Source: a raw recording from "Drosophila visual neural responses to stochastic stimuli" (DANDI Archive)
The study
The authors alter ion channel expression in single cell types of the fly motion-detection circuit and ask how the timing of these inputs sets the speed tuning of motion detection. Direction-selective T4 (light edges) and T5 (dark edges) cells are imaged by two-photon microscopy in the optic lobe of living flies viewing visual stimuli.

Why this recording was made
It is one of many, covering manipulated flies and controls, and was not chosen for what it shows. This female carries RNAi against the potassium channel slowpoke in Tm3, an excitatory input to T4. T4 and T5 express GCaMP6f (brighter when calcium rises). Left: fluorescence. Right: dF/F against each pixel's 25th percentile in the clip, -39.2% (black) to +549.4% (white). It covers the first 780 of 12762 raw frames, 4 averaged per frame, about 0.31 s apart, 0 to 59.69 s at the stated 13 Hz (the series header says 3 Hz, taken as an error). Stimulus timing and scale are not recorded. Frames appear already motion-corrected, so black margins and jumps can occur; 12 strongly shifted raw frames were moved back. Stripes or uniform flicker are probably stray stimulus light. Averaging hides fast events.
Question for this clip: does T4/T5 calcium signal change during this minute, and if so where and when?

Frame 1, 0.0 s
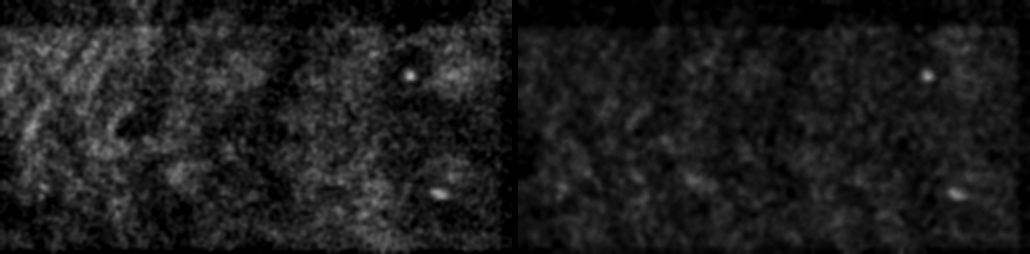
T4 and T5 are the first strongly direction-selective cells in the fly's motion pathway. T4 dendrites in the medulla compare inputs from neighbouring points in visual space that differ in timing, and respond to moving light edges; T5 dendrites do the same in the lobula for dark edges. Both send axons to the lobula plate, where four layers each represent one direction of motion. Tm3 is a cholinergic, ON-responding input to T4. Slowpoke is a calcium-activated potassium channel that helps repolarise neurons, so its knockdown could alter the timing of Tm3's signal, and with it T4's speed tuning. T5 does not rely on Tm3 in the same way. GCaMP6f reports the resulting calcium, more slowly than the underlying voltage.

At the start, most of the labelled neuropil appears quiet: the faint, grainy fluorescence has little matching structure in dF/F. Parallel streaks on one side are probably bundled neurites, though the layer cannot be identified. Two compact spots on the opposite side stand out in both panels, so they are above their own low baselines. They may be active terminals or neurite segments with raised calcium, but one frame cannot exclude bright structures displaced by movement. No stimulus response can be assigned yet.

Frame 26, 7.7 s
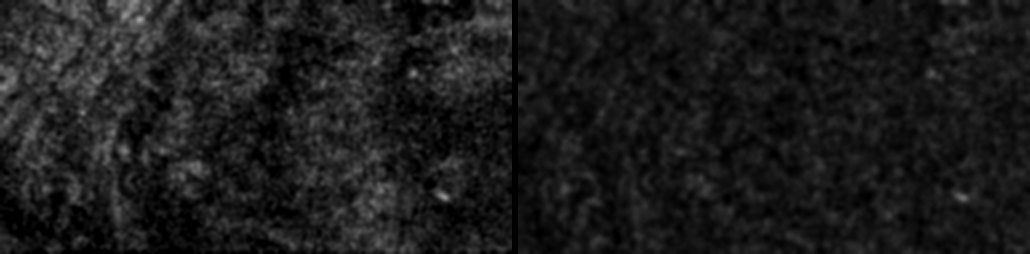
T4 and T5 show no travelling or layer-restricted calcium rise over these 7.7 s: dF/F stays low and grainy across the neuropil. The one shared change is a brief brightening at 0.3 s, about 11% above the level that follows, which settles within about 1.5 s. It is partly proportional to resting fluorescence, so the labelled cells may contribute, as they could if the screen had just come on, but an effect of starting the acquisition is equally possible. After that, either the fly saw no effective motion, or the responses were too weak or brief to survive averaging.

The two compact spots behave differently. The upper one loses about a third of its contrast by 0.3 s and then fluctuates near that level without decaying further. The first frame was displaced, so a small change in focus explains this at least as well as a falling calcium signal. The lower spot dims around 2.5 s and recovers partly, probably a persistent labelled varicosity or neurite segment with fluctuating calcium or focus. The parallel neurites sharpen and blur without a lasting dF/F rise, which favours small tissue movements over activity. Nothing here yet reveals an effect of slowpoke knockdown in Tm3.

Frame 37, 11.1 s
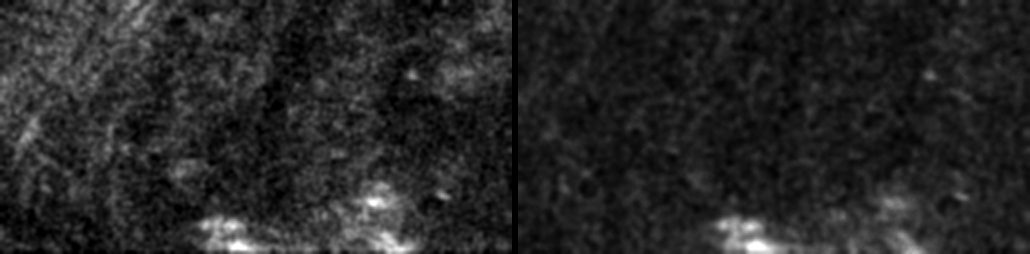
T4/T5 neurites along the lower edge of the field now show the first strong calcium rise of the clip. The cluster farther from the parallel neurites lights up first, at 10.8 s; a second follows by 11.1 s, and its dF/F approaches the top of its scale. The two compact spots nearby keep their positions and the surrounding texture stays in register, so calcium entry is a better reading than movement.

Since about 8.9 s a diffuse background has also been building up, in dark tissue as well as in labelled neuropil. It is probably stray light from a screen that is growing brighter, as when a bright edge spreads across it. So steep and local a calcium rise then fits a few neighbouring columns being driven as the edge reaches their receptive fields, which would favour T4 (in other work T4 responds to brightness increments; PMC5582866).

Earlier, at 9.8 to 10.5 s, one or two of the parallel neurites brightened modestly in place, also in dF/F, then faded. They could serve columns the edge reached sooner, or a slight change in focus could have revealed them. The effect of Tm3 slowpoke knockdown stays untested.

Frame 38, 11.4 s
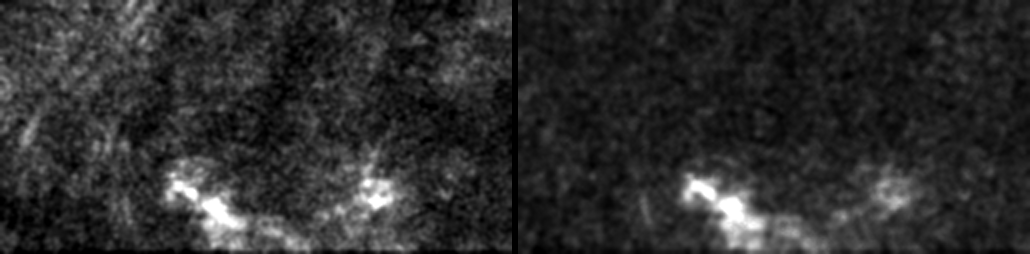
The calcium rise is advancing inward through the T4/T5 arbors. Beside the cluster that lit up at 11.1 s, a branched chain of swellings reaches about 15% of the field height deeper into the neuropil, with dF/F at the top of its scale where it was near baseline one frame earlier. The second cluster moves inward too, keeping its inner part and losing its outermost bright spot, and a weaker band along the edge lies between them. Two separate zones stepping inward together within about 0.3 s fit neighbouring columns being recruited by one moving edge, as the still rising background light suggests.

The bright pair near the edge could instead be the same structures displaced inward, and both compact spots have faded. But the parallel neurites and the surrounding texture stay in register to within about 1% of the field height, far less than the advance. Any movement would therefore have to be in depth and confined to the bright arbors, which is unlikely. Decay in place behind the advance would confirm calcium.

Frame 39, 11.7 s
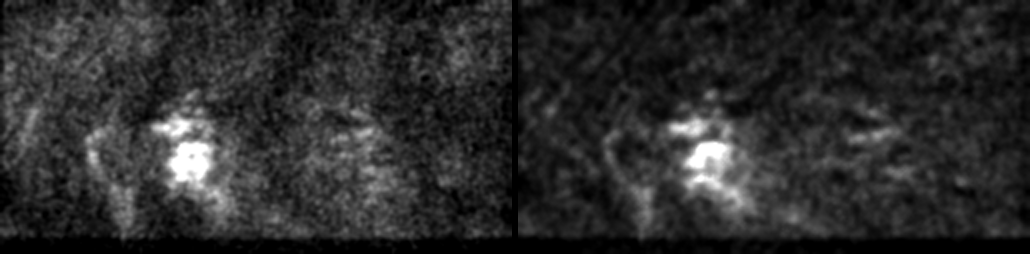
The calcium signal in the T4/T5 arbors takes another step inward, and the brain also jolts within the plane. This frame lies about 6% of the field height out of register and includes displaced raw frames, which explains the wider blank margin and some of the blur. Once that offset is allowed for, the compact bright mass still lies about 15% of the field height deeper than the chain of 11.4 s, the same step as in the previous 0.3 s. The chain's own site has fallen by about a third, as GCaMP6f should once calcium entry stops, so the pattern is rearranged because new columns light up as earlier ones dim.

The second cluster shrinks to faint streaks, but these also lie further inward than before, so the weaker zone is advancing alongside the strong one. A hooked neurite appears beside the parallel neurites in both panels. It may be filling with calcium, although blur from the jolt makes its shape unreliable. A passing edge remains the likeliest drive.

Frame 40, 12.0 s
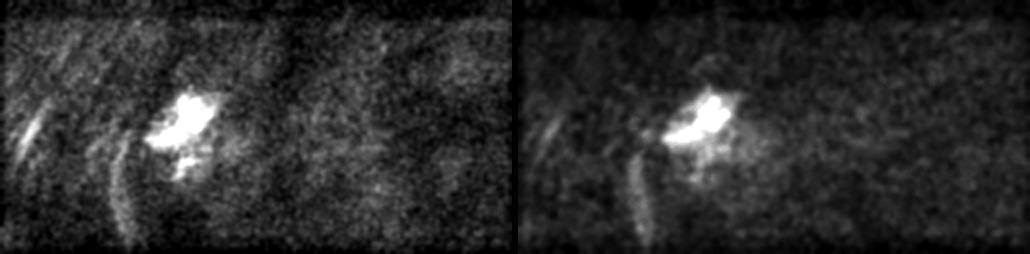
The calcium signal keeps advancing through the T4/T5 arbors at the same pace. The compact mass is replaced within 0.3 s by a larger, oblique body about 17% of the field height deeper, and the sites lit at 11.4 and 11.7 s are now dimming in turn. The hooked neurite gives way to a longer, smoother process running to the edge.

The blank margin is now on the opposite side, so the registration has changed again, but the residual offset is only about 2% of the field height and cannot produce the advance. Averaging displaced raw frames probably smears the body, so its oblique shape should not be taken as the outline of one structure. It saturates both panels, which hides its true dF/F. Most of the remaining neuropil stays low, so the activity is confined to a narrow band of neighbouring columns, and the background light is still high. That is what a moving edge should do, though a contribution from depth movement cannot be excluded in a frame this blurred.

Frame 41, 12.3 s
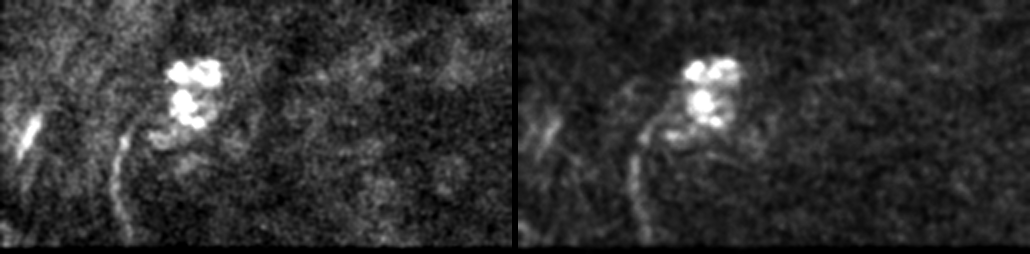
The T4/T5 calcium signal now resolves into rounded swellings, which look like the varicosities or terminals of a small group of neurons in neighbouring columns. The oblique mass of 12.0 s gives way to an outer cluster of two or three swellings and an inner cluster with smaller beads beside it; the outer one lies beyond the earlier mass and is newly lit. With less smear in this frame, the single large body seen at 12.0 s was probably several such swellings blurred together.

The long process stays nearly in place but becomes thinner and beaded, and in dF/F a faint arc runs from its end toward the swellings. It may be the neurite supplying them, though the link is not proven. One of the parallel neurites has also brightened strongly toward its far end since 12.0 s, so more than one set of neurites is active.

The swellings still saturate dF/F while the surrounding neuropil stays low. The registration offset is the same as at 12.0 s, so the step outward between the two frames is not sideways movement.

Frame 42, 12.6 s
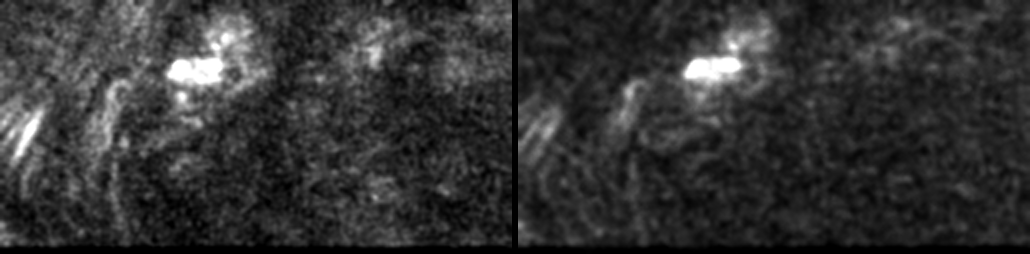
The calcium signal passes to the next T4/T5 columns while the last ones decay. The paired swellings stay in place and still saturate dF/F, but now look broader and merged; the cluster nearer the long process drops from saturation to a faint remnant, and small beads with a hazy surround light up beyond the pair. The lost cluster falls steeply, but sites passed earlier in this sweep have also lost about half of their dF/F within 0.3 s and most of it within 0.6 s, a pace compatible with GCaMP6f.

The frame keeps the registration of 12.3 s and the surrounding texture still matches, so the change is better explained by calcium than by a shift of plane. The long process becomes a hooked, diffuse strand with a fainter shaft, and several more parallel neurites brighten briefly; these could be other active neurites, or show that a small depth change contributes. The weaker zone across the field has lit up again further inward. Most other neuropil stays low, as expected if an edge drives only the columns it is crossing.

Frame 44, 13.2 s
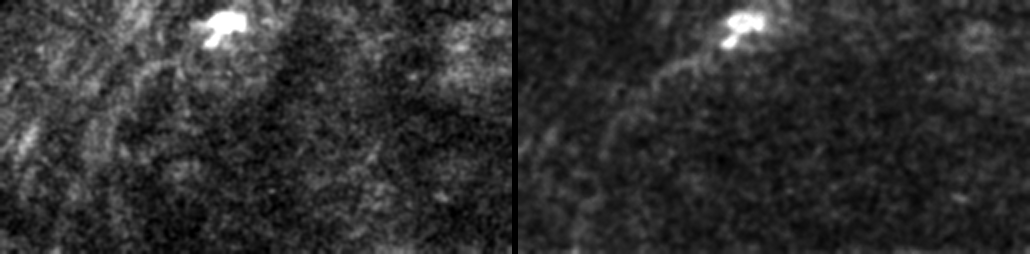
The active site in the T4/T5 neuropil has now crossed almost the whole field from the edge where it appeared at 11.1 s, probably involving a different stretch of arbor at each step. The merged pair falls to one small bead and haze by 12.9 s, as the dim beads beyond it brighten to saturation; by 13.2 s only a compact mass with a short tail remains, still further on. A compact spot on the opposite side and the parallel neurites stay in place.

A moving edge driving retinotopically neighbouring columns in sequence is the best reading. The band has travelled at a steady 40% or so of the field height per second, each site has risen and dimmed where it was, and the landmarks have stayed in register for most of the crossing. The plane sliding through obliquely running neurites would not be expected to give so constant a pace. The parallel neurites dim over the same interval, which could be their own calcium falling or a slight depth change. The long process now reaches almost to the mass as an arc, strengthening the case for a shared neurite. The background light, still higher than before 9 s, suggests a bright edge and so T4, but T5 is not excluded.

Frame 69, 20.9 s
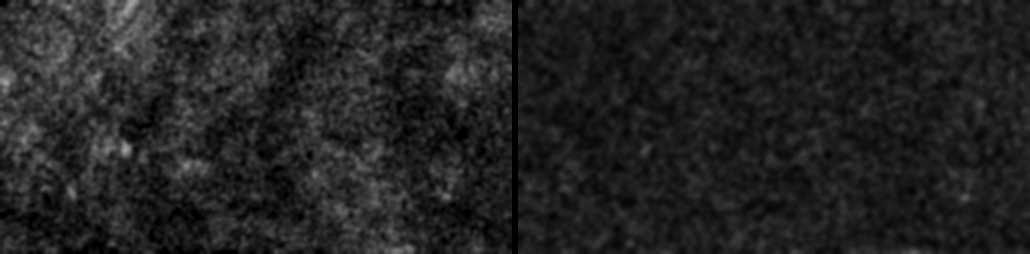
The T4/T5 neuropil has returned to a low-calcium state and stays there. The saturated mass fades at the field edge and is close to background by 13.8 s; by 14.5 s the long process leading toward it has gone too, and through 20.9 s dF/F is low and grainy. That decay is compatible with GCaMP6f once calcium entry stops, and the joint loss of mass and process fits one connected neurite.

The landmarks, including the compact spot on the opposite side and the hazy patches, remain recognisable as the bright structures vanish, so a lasting change of plane is unlikely. The diffuse background, in contrast, stays raised over dark and labelled tissue until about 20 s, and is just starting to fall. It probably reports a screen left bright after the edge had passed: other flies of this dataset, including an unmanipulated control, show the same light step and calcium activity at about the same time. Cells tuned to motion should be quiet under a steady bright screen, as they are here. The episode of about 2.5 s was therefore probably a response to a bright edge. It does not by itself reveal an effect of Tm3 slowpoke knockdown.

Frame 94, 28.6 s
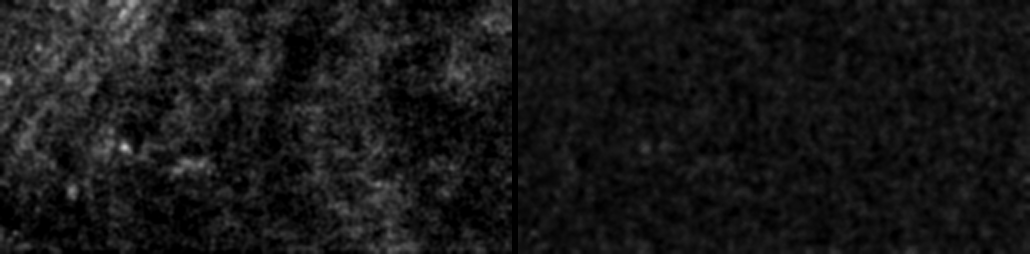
A second calcium sweep crosses the T4/T5 neuropil, in the same direction and along the same path as the one at 11 to 13 s but weaker. Near the edge where that episode began, faint streaks rise at 23.1 s; by 23.4 s the patch just inside the parallel neurites is bright with stacked bands above it; by 23.7 to 24.3 s the brightest swellings lie progressively deeper, and by 24.6 to 24.9 s only a dim patch remains near the far edge. A weaker zone across the field advances alongside, as it did before. The activity reaches about 420% dF/F at its strongest point and does not saturate. It is over by 25.2 s, with no further rise through 28.6 s.

The parallel neurites and nearby spots keep their positions throughout, so calcium entry is the better reading. Meanwhile the background light falls evenly over dark and labelled tissue from about 20 s to 26 s, as if the screen were darkening. That points to a dark edge moving in the same direction, and so probably to T5, whose axons end in the same lobula plate layers as those of T4 (PMC5582866). The parallel neurites do not brighten this time. The effect of Tm3 slowpoke knockdown remains untested.

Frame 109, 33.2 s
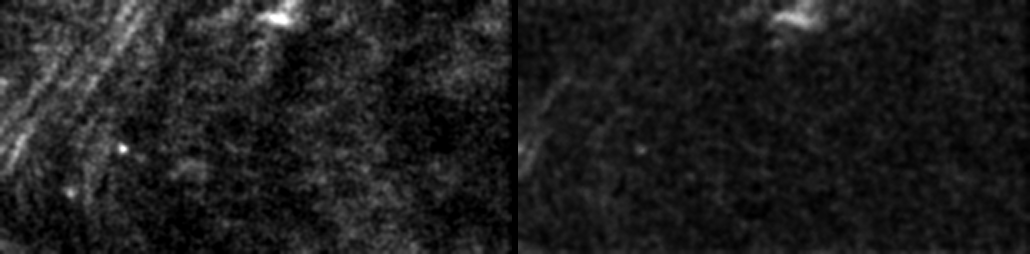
A local calcium rise is starting in T4/T5 arbors after almost 8 s of quiet. Through 31.7 s dF/F stays grainy and low, and only the compact spot flickers. By 32.6 s the parallel neurites are slightly brighter in both panels. By 33.2 s they stand out as separate strands, the rise now clearest toward their far end, and a patch at the field edge opposite the 11.1 s clusters has brightened steeply, with a fainter tail reaching inward. Most neuropil between them stays low.

The two spots hold their positions, so sideways drift of the whole brain cannot produce the patch. The neurites also become sharper, however, so a small depth change could be helping to bring them into view. The background light has been climbing again since about 32 s, probably because a bright edge is spreading over a dark screen. Parallel neurites also brightened just before the 11.1 s episode, when the light was climbing, but not at 23 s, when it was falling. They may therefore belong to cells that prefer bright edges, as T4 does. Fading in place would favour calcium.

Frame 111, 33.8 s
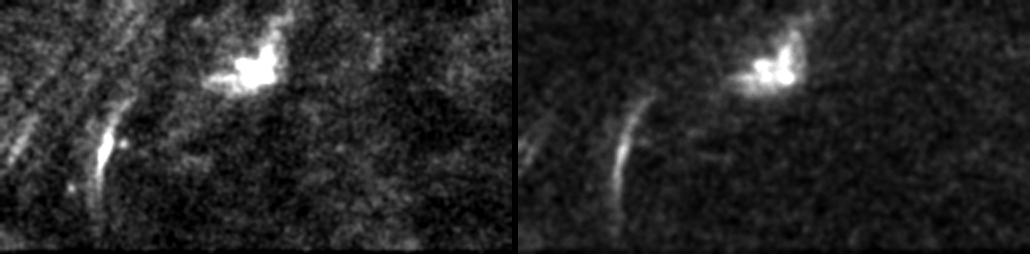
T4/T5 neurites are being driven in sequence, as calcium rises along a path leading inward from the field edge. The edge patch of 33.2 s extends by 33.5 s into a branched, kinked arbor. By 33.8 s the brightest part is a cluster of swellings deeper in the neuropil, saturating dF/F, while the starting site has faded to a weak tail. Meanwhile a curved process beside the compact spot brightens, first as a broad set of strands and then as one sharper strand, while most parallel neurites dim.

Both compact spots and the hazy patch beyond them stay in place, which makes tissue movement a poor explanation. The advance runs opposite to the 11 to 13 s episode and along a separate strip of neuropil, about a tenth of the field width farther from the parallel neurites. Edges moving in opposite directions should do this: each of the four lobula plate layers receives T4 and T5 cells tuned to one direction (PMC5582866), so the opposite direction should recruit a different layer. The layers cannot be named here. The rising background light again suggests a bright edge and T4. Any Tm3 slowpoke effect remains unknown.

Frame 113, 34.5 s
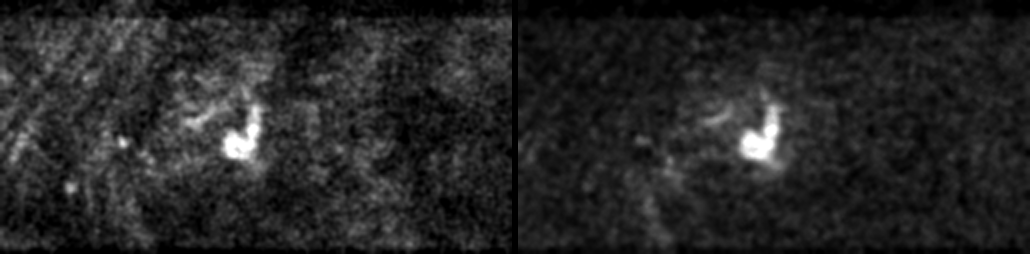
Calcium activity in the T4/T5 arbors is passing from one small group of swellings to the next, continuing inward from the field edge. The cluster that saturated dF/F at 33.8 s falls within 0.3 s to a loose mesh of dimmer beads, with about 40% of its dF/F left. A few beads deeper in the neuropil are already faintly raised by then. By 34.5 s a hooked chain of swellings at that deeper site saturates dF/F, while the earlier cluster is almost gone.

The overlap, with both sites weakly lit, fits neighbouring columns handing over better than one bright object sliding past. Both compact spots stay in place apart from a registration shift of 1 to 2% of the field height. The curved process splits into faint strands and fades, as a falling calcium signal or a small depth change would cause. The cluster's decay, to less than half in 0.3 s and nearly gone in 0.6 s, is fast but compatible with GCaMP6f when each column is driven only briefly. A passing edge remains the likeliest drive, since the background light is still rising.

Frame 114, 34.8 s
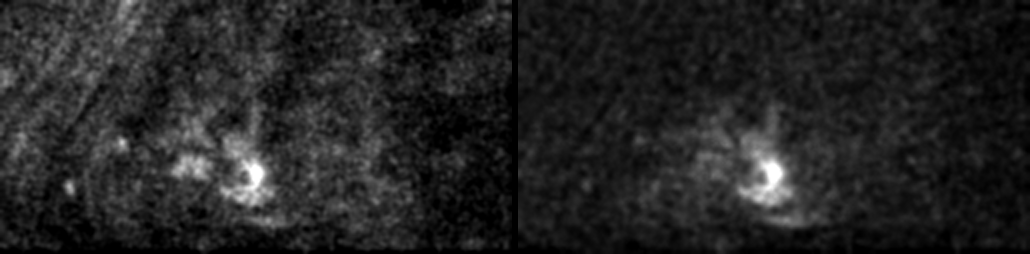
Calcium activity in the T4/T5 arbors is still moving stepwise, now toward the field edge where the 11.1 s episode began. The hooked chain that saturated dF/F at 34.5 s falls to less than half within 0.3 s, leaving haze and a dim upright segment. A compact swelling just beyond it saturates instead, in a spot where only a faint tail was raised one frame earlier. A fringe of weaker beads curves around its far side, and a thin strand appears closer to the edge, perhaps the next arbors being recruited.

The chain's upright segment dims without shifting, and both compact spots hold position. That favours falling calcium over one bright object sliding past, even though the registration margin has switched sides. The nearby strand blurs into a diffuse patch, so some depth change may contribute, but the chain's decay matches that of the columns lit before it and needs no movement. Most surrounding neuropil stays low, so the activity remains confined to a small group of neurites, as a passing edge could produce.

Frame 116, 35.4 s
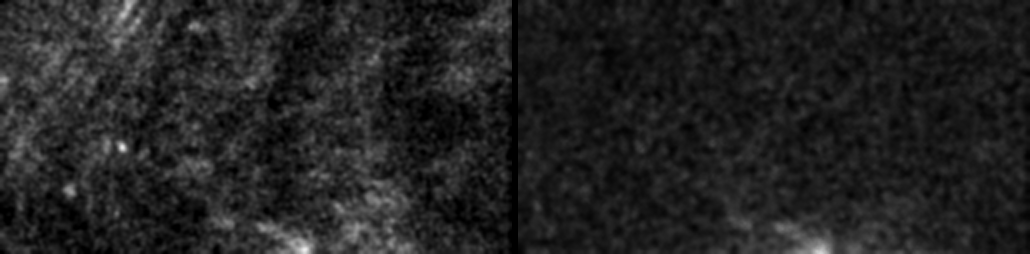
The T4/T5 calcium signal completes its crossing here, passing out through the edge where the 11.1 s episode began, about 2.2 s after it entered on the opposite side. The swelling that saturated dF/F at 34.8 s falls to a dim mesh by 35.1 s, as the faint strand nearer the edge brightens sharply in nearly the same place. That supports the strand as the next arbor recruited. By 35.4 s the mesh is near baseline, and the brightest neurite lies further along at the edge, with weak tails and a hazy patch beside it.

Both compact spots hold position, so sideways tissue drift explains this poorly. The registration jump at 35.1 s cuts off part of the edge signal, so its full size is unknown. The pace, nearly half of the field height per second, was steady and close to that of the 11 to 13 s episode, but reversed and in a neighbouring strip of neuropil, with almost no strongly driven tissue shared between them. That is strong support for edges crossing the same part of visual space in opposite directions and driving oppositely tuned T4/T5 cells. The interior neuropil is quiet again.

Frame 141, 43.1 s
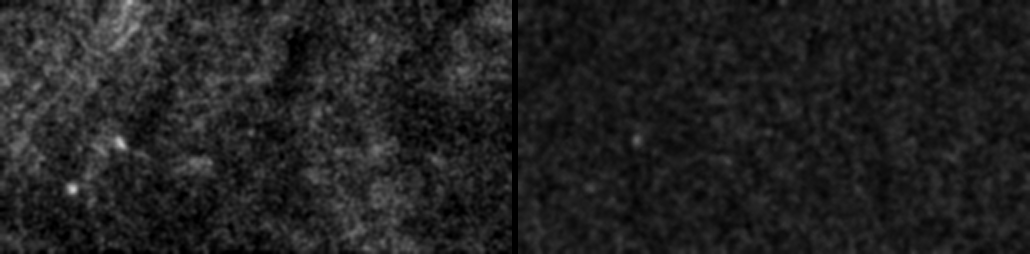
The T4/T5 arbors return to low calcium after this crossing. The neurite at the field edge, still bright at 35.4 s, is nearly at baseline by 36.0 s, and dF/F stays grainy and low across most of the neuropil through 43.1 s. The landmarks remain recognisable, so loss of the plane is unlikely to explain the quiet. The background light finishes climbing by about 38 s and then holds nearly level, as it would with the screen left bright and no edge moving.

One small group of neurites has a weaker, separate rise. A short patch at the inner border of the parallel neurites, nearer the far end of the field than the 23.4 s site, appears at about 36.9 s, is brightest at 37.8 s and is gone by 39.4 s. It stays in place while the landmarks hold still, so weak calcium entry is more likely than movement. It coincides with the end of the light's climb, so the last part of the edge could have driven it, but this is a guess.

The two compact spots gain contrast and the upper one holds a slight dF/F rise from about 39 s. Both have brightened gradually for many seconds, which favours slow depth drift over calcium.

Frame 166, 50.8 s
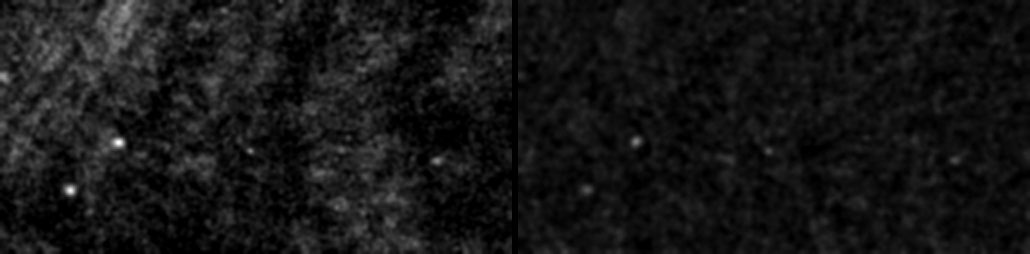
T4/T5 arbors show one more calcium sweep, a weak one that lasts from 45.5 to 47.1 s. A faint patch appears near the edge where the 33.2 s crossing entered, and by 45.8 s it lies a little inward. At 46.2 s a compact site in mid-neuropil with diffuse signal around it reaches almost 200% dF/F, at 46.5 s the haze is deeper, and by 46.8 to 47.1 s the last faint signal leaves at the opposite edge. The path and direction are those of 33 to 35 s, at a small fraction of its strength. The arbors are otherwise low through 50.8 s.

The background light falls evenly from about 45 to 49 s, which also darkens the haze between structures. That suggests a dark edge moving in the same direction as the 33 s edge, with T5 the likelier responder, weakly or partly out of focus here. The parallel neurites again fail to brighten while the light falls.

The two compact spots, both slightly raised in dF/F, and a small spot across the field change only slowly, most simply through depth drift. A tiny bead in mid-neuropil at 50.8 s is different: it is absent at 50.5 s, so it is too brief for drift and may be a short calcium event or noise.

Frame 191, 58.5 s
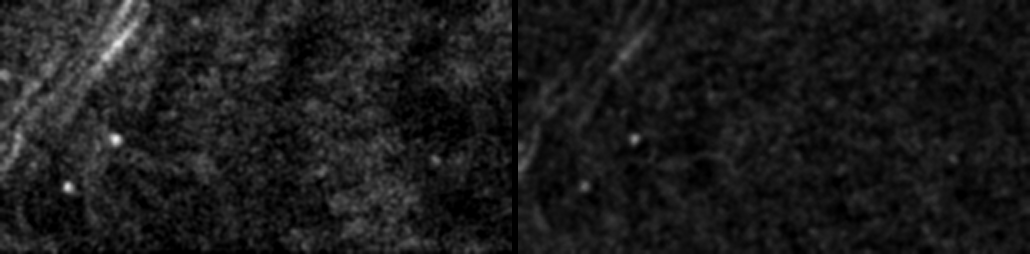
The parallel neurites probably begin a modest calcium rise at the end of this interval, after the T4/T5 arbors had stayed low since 50.8 s. Only one short segment of a strand is sharper by 57.2 s, with little dF/F change. By 58.5 s several strands stand out in both panels, including a stretch at the field edge, and a thin dF/F strand runs from near the upper compact spot into mid-neuropil. dF/F stays far below saturation, and the rest of the neuropil remains quiet.

Both compact spots nearly hold position, so sideways drift is unlikely, but the strands also sharpen, so a small depth change could contribute. The background light starts to climb at about 57 s, after holding low since 50 s, as it did before the 11.1 s and 33.2 s episodes. The same group of neurites brightened then too, though not the same strands each time, and not when the light fell at 23 s and 46 s. This may therefore be the lead-in to another sweep driven by a bright edge, though no crossing has appeared yet.

